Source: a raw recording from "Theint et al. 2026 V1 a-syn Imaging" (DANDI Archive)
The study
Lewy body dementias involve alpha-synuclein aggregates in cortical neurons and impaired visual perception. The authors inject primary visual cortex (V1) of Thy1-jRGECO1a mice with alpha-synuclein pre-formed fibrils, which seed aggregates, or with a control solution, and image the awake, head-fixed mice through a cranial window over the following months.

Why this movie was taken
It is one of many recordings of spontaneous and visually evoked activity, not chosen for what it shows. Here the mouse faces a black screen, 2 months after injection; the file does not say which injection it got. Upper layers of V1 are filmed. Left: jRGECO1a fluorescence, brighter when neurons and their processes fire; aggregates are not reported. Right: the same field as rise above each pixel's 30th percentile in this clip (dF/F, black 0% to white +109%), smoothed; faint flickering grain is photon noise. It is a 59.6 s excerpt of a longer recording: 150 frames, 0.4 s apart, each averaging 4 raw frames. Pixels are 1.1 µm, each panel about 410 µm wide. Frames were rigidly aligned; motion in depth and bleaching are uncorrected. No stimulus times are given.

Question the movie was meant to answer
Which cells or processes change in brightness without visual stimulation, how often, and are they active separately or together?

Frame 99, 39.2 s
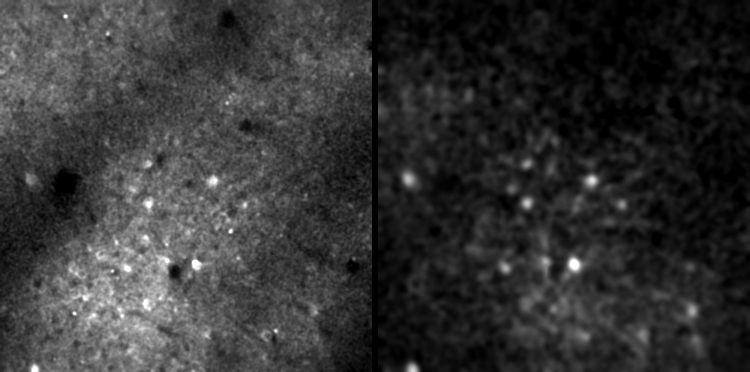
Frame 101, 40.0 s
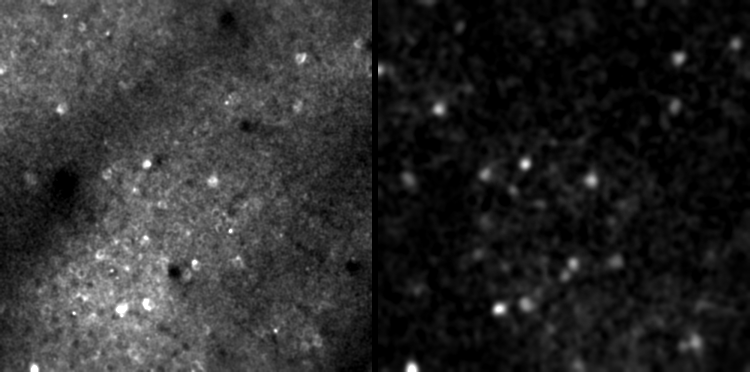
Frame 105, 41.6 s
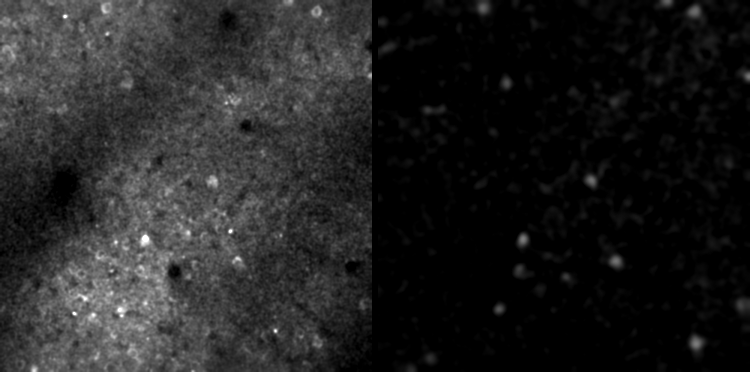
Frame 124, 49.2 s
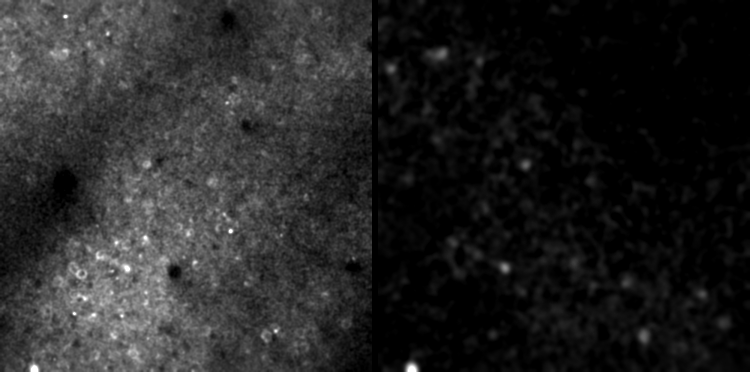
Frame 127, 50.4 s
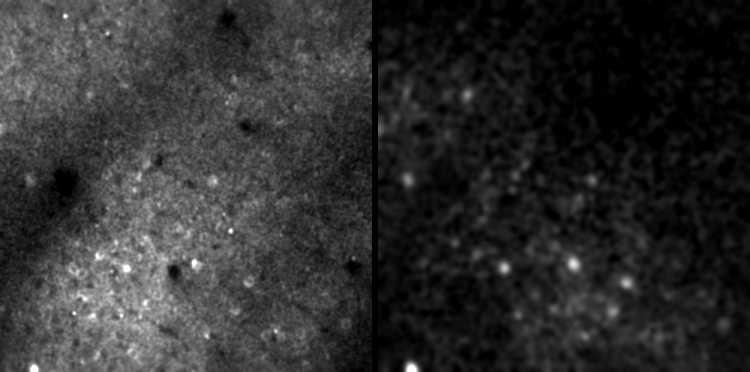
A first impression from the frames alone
Nearly the same constellation of cells lights up in two broad coactivations 11 s apart. Frames: in the close-ups at 40.0 s and 51.2 s, four central sources occupy matching positions (two below the shadow, a compact one between them, and the central ring). The cell about 16 µm from the central vessel's neighbour and a cell further right are also shared, and the lower-edge soma is bright both times. Three of the four persist together at 51.6-54.4 s. The 8.4 s event shows a largely different set. Inference: this may be a recurring ensemble selected by one kind of shared input, distinct from the one driving the 8 s event. The serious alternative is that both moments coincide with a changed tissue position, so the same optical plane could reveal the same cells. Their separate fluctuations after 51.2 s favour real firing but do not settle it.

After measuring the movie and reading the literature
Two bursts share a third of their cells
In one minute of film from a mouse facing a black screen, two bursts of visual-cortex activity about 11 seconds apart shared 9 of their 25 and 29 active cells, about three times the chance number, but one pair of bursts cannot show a lasting cell group and a small change of focus is not ruled out.

Some of these cells do come back, but fewer than the reader thought. In this mouse facing a black screen, V1 activity gathers into bursts near 3, 9, 40 and 52 s. The bursts at 40 and 52 s recruited 25 and 29 detected sources and shared nine, when about three were expected. Keeping each cell's own activity count still leaves nine against 3.2 (p=0.0025-0.0055 over the six event pairs), though the strictest cell threshold weakens it to five against two (p=0.097). Cutting the clip into arbitrary bins gives no familywise significance (p=0.19-0.48). About two thirds of each burst is therefore unshared. The ~9 s burst overlaps neither later one beyond chance, as the reader said. Most named cells are among the nine; the cell beside the vessel is weak in the second burst.

What cannot be tested matters most. There is no z-stack, no behavioural record, and only one minute of a five-minute recording. The one depth test available goes against a purely neural reading: background away from the cells also looks alike in the two bursts, and removing its leading pattern leaves four or five shared cells against about two. In earlier quiet windows, likeness to the 40 s background also goes with slightly brighter shared cells (rho 0.52), and the 51 s burst has some extra losses of brightness. That pattern could be a small focus change or neuropil firing.

Four observations favour firing. The nine cells keep their shapes but follow different time courses, one falling as another rises. They rise 39-105%, while static dots change by a median of 2-4%. Frames 136-145 resemble the 40 s background about as much as frames 131-135, yet only two of the 25 cells are active in each half of them. The 9 s burst has the same texture change with different cells.

In the four other spontaneous movies, none of 20 event pairs overlapped beyond chance, though those bursts were weaker. The grating movie gave strong repeats 32 s apart, so the method can find recurrence.

I take this as a partly recurring spontaneous group, cause untested. Averaging four frames blurs order but cannot make cells return 11 s later; the excerpt hides how often they do. Recurring spontaneous ensembles in mouse visual cortex are already published (PMC8376248), as are fidget-locked responses (PMC9512619). Nothing in kind is new. A similar recruitment order (rho 0.90, n=9) is post hoc and shrinks with other measures. The source paper could not be read, and the injection is unknown, so nothing follows about alpha-synuclein.

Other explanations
1. Depth shift exposing the same cells: about 15% as main cause, about 40% as a contribution. For: the regression and similarity results above; template correlation 0.76 quiet, 0.73-0.74 at 40 s, 0.71-0.73 at 51 s; static puncta change by median 2.4% at 40 s, 3.6% at 51 s, 1.3% quiet, with up to 16.5% and 12.8% in single puncta; at 51 s both gains (1.7-2.1%) and losses (0.8-1.0% of pixels) rise. Against: the 8 s event shows the same texture drop with other cells; shared cells rise 39-105%; distinct time courses; few of the cells return at frames 136-145. Neuropil firing could also make the background alike, and then regression removes real signal. No calibration exists.

2. Chance plus selection of the event pair: about 15%. Against: corrected p=0.0025-0.0055 at z>5. For: threshold dependence and binned familywise result; two events only.

3. Running, whisking or arousal as the shared drive rather than a local ensemble: plausible subset of the main explanation; untestable.

4. Alpha-synuclein effect: cannot tell; injection unknown, no groups.

5. Processing. Four-frame (0.4 s) averaging merges firing within 0.4 s and blurs order, but could not bring the same cells back 11 s later. The 30th-percentile baseline and rigid alignment do not create it either; I used the left panel with my own baseline. Excerpting to 60 of 300 s matters: other events, and so the true recurrence rate, are unseen. Single-plane imaging leaves rival 1. Splice or repeated frames are not supported: the two epochs' backgrounds correlate only weakly.

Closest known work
Nearest: PMC8376248 (Long-term stability of cortical ensembles, eLife 2021), passages opened, a check. Same: awake mouse visual cortex layer 2/3, spontaneous two-photon activity, groups repeatedly coactive, Jaccard similarity and shuffles. Differs: 5-minute sessions, many recurrences followed for weeks, GCaMP6, frame similarity above 2/3; here one event pair, Jaccard 0.20, jRGECO1a. Left as new: nothing in kind; only a weak, single further example.

PMC9512619 (fidget responses in visual cortex, eNeuro 2022), passages opened, a check. Same: spontaneous behavioural events evoke consistent response types in many neurons, a possible cause. Differs: behaviour filmed and trials averaged.

PMC8643497 (Brain Commun 2021), passages opened, a check. Striatal fibril seeding raises pairwise correlations during whisking in somatosensory cortex, not when stationary. Differs: area, seeding site, no recurring-set test.

PMC7318612 (z-motion artefacts, J Physiol 2020), not opened, abstract in search only, a check: supports that the depth rival is a recognised problem.

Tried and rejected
- Circular-shift surrogates: low p for this pair but also for some unrelated pairs, because they destroy the bursts; replaced.
- First background regression removed the overlap (3 shared, p=0.18; then 0), but its mask let active-cell halos into the regressor (PC1 explained 80% of one cell); redone mask-aware in a check, where the effect is smaller but still against the claim.
- Gain/loss maps with surround normalisation gave 74 shared gains and 79 shared losses; halos around bright cells contaminate these, so a check was preferred. The 51 s event still has extra losses there.
- Shared-cell tuning in the grating movie: vessels align roughly, but local matches are poor (5 of 9 pass a lenient cut), mean pairwise correlation 0.01; no conclusion.
- The other 2-month spontaneous movie of this mouse could not be matched.

